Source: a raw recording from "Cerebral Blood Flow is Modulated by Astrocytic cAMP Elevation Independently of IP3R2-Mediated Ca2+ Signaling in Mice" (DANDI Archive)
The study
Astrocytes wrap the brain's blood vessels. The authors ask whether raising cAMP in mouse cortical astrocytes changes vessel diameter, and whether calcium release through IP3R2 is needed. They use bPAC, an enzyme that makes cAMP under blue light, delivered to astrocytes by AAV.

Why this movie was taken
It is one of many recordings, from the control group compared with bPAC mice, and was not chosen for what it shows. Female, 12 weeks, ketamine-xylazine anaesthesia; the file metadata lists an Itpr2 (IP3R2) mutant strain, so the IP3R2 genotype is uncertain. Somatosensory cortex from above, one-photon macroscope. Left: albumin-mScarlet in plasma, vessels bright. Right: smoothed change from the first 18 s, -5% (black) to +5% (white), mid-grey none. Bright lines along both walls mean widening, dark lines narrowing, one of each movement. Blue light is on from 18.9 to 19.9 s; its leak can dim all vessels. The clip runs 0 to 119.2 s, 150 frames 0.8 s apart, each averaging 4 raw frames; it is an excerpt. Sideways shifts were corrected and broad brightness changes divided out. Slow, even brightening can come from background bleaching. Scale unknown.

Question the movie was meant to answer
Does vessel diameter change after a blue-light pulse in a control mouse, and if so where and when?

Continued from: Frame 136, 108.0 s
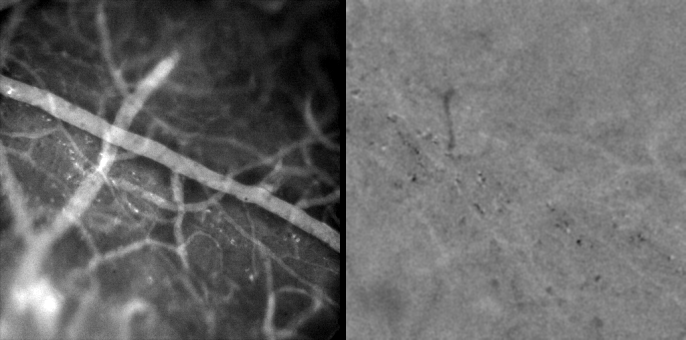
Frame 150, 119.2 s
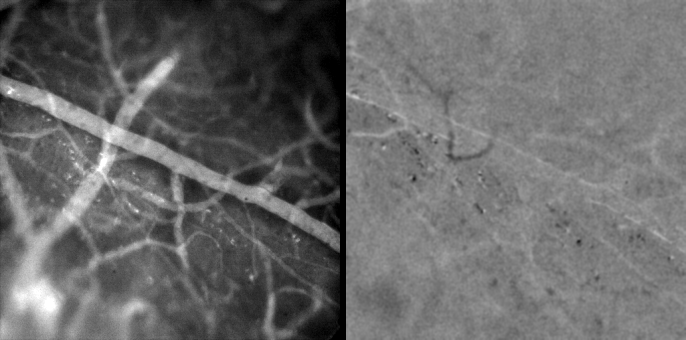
The probable artery swings from its strongest narrowing to its strongest widening as the clip ends. It is about 1.4% below baseline at 112.0 s, with faint dark lines along both walls, back to baseline by 113.6 s, and about 1.6% above it at 119.2 s, with bright lines along most of its length and no opposing dark lines. Coming about 99 s after the light, this probably reflects smooth-muscle vasomotion. The vein shows no paired wall change.

The junction keeps dividing red-cell-rich parcels. One fills the route and outlying branch at 109.6 s and largely leaves the stem by 112.0 s; others darken it at 113.6 and 119.2 s. The fluctuating branch's side branch brightens at 113.6 s and, with the branch, at 119.2 s, probably with plasma.

Overall, this control artery shows recurrent swings of about 1% along its length, including before the pulse, but no sustained response. A small early light effect cannot be excluded from one trial.

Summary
A probable pial artery crosses a probable vein of similar width, while fine vessels of uncertain type pass blood around them. Arterial smooth muscle sets calibre, and branch points divide red cells and albumin-labelled plasma unevenly. Both processes were active before the blue light. The artery widened by about 1% at 0.8 to 2.4 s and 17.6 to 18.4 s and narrowed by about 1% between, and dark, probably red-cell-rich parcels crossed it from about 4 s. During the pulse (19.2 s) vessels dimmed across their full widths and recovered by 20.0 s, as expected from light leak. The artery then kept swinging: wider at 25.6 to 30.4, 44.8, 52.8, 59.2, 67.2 to 76.0, 84, 91, 101 to 107 and 119.2 s, narrower near 24, 41.6, 80 and 112 s. Its segments moved together while the vein did not follow, and the swings lie mostly between 0.04 and 0.13 Hz, the band used for arteriolar vasomotion in other mouse work (PMC12096159). The junction beside the vein repeatedly sent dark parcels along its branches, alternating with plasma; flow in one branch slowed at about 42 to 46 s and stood still at 56.0 to 58.4 s.

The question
The movie answers partly. It shows no sustained diameter change after the pulse: the artery is slightly narrow at 22 to 25 s and at baseline at 36.8 s. Its first widening, about 6 to 11 s after the light, runs along most of the artery and averages 0.8%, with a peak near 1.0%. The widenings before the pulse peaked at about 1.1%, and later ones reached 1.3 to 1.6%. It lasted somewhat longer than those before the pulse, so a small, brief light effect is possible, but vasomotion is the simpler explanation. In naive mice a single 100 ms blue pulse at higher local intensity dilated arterioles by about 14% (PMC5290324); nothing of that size happened here, though the light dose here is not known. Vein width drifted by less than 1%, without a step at the pulse. One trial with an 18 s baseline cannot exclude a response below about 1%. Fine-vessel calibre remains unresolved because plasma content also changes their brightness.

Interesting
1. The stem leaving the junction normally carries parcels at about four artery widths per second, yet it slowed to under one at about 42 to 46 s and stalled for about 2.4 s at 56.0 s. At the stall, and in similar episodes at 36.8, 47.2 and 62.4 s, the wider limb was bright while other fine vessels went dark together, as if supply shifted between pathways. Artery calibre tracks these shifts only weakly. I am confident that the contents stopped, less sure that red cells cause the darkening. Labelling red cells and imaging faster would test this.

2. The artery swings by about 1% in step along its visible length, although the wall lines look patchy. Smooth muscle is probably coupled or driven by a shared upstream signal. Confidence is moderate: breathing or pulse sampled at 0.8 s could contribute. Smooth-muscle calcium imaging with heartbeat and breathing records would test it.

3. The perivascular specks, possibly macrophages, develop dark points and bright-dark pairs that strengthen through the clip. Similar pairs appear in other control mice, and the tissue drifts by a few hundredths of a pixel, so slow drift and bleaching are the likeliest causes; moving albumin-filled vesicles are possible. Confidence is low. A macrophage marker such as CD206, with high-resolution imaging and an independent tissue landmark, would distinguish these.

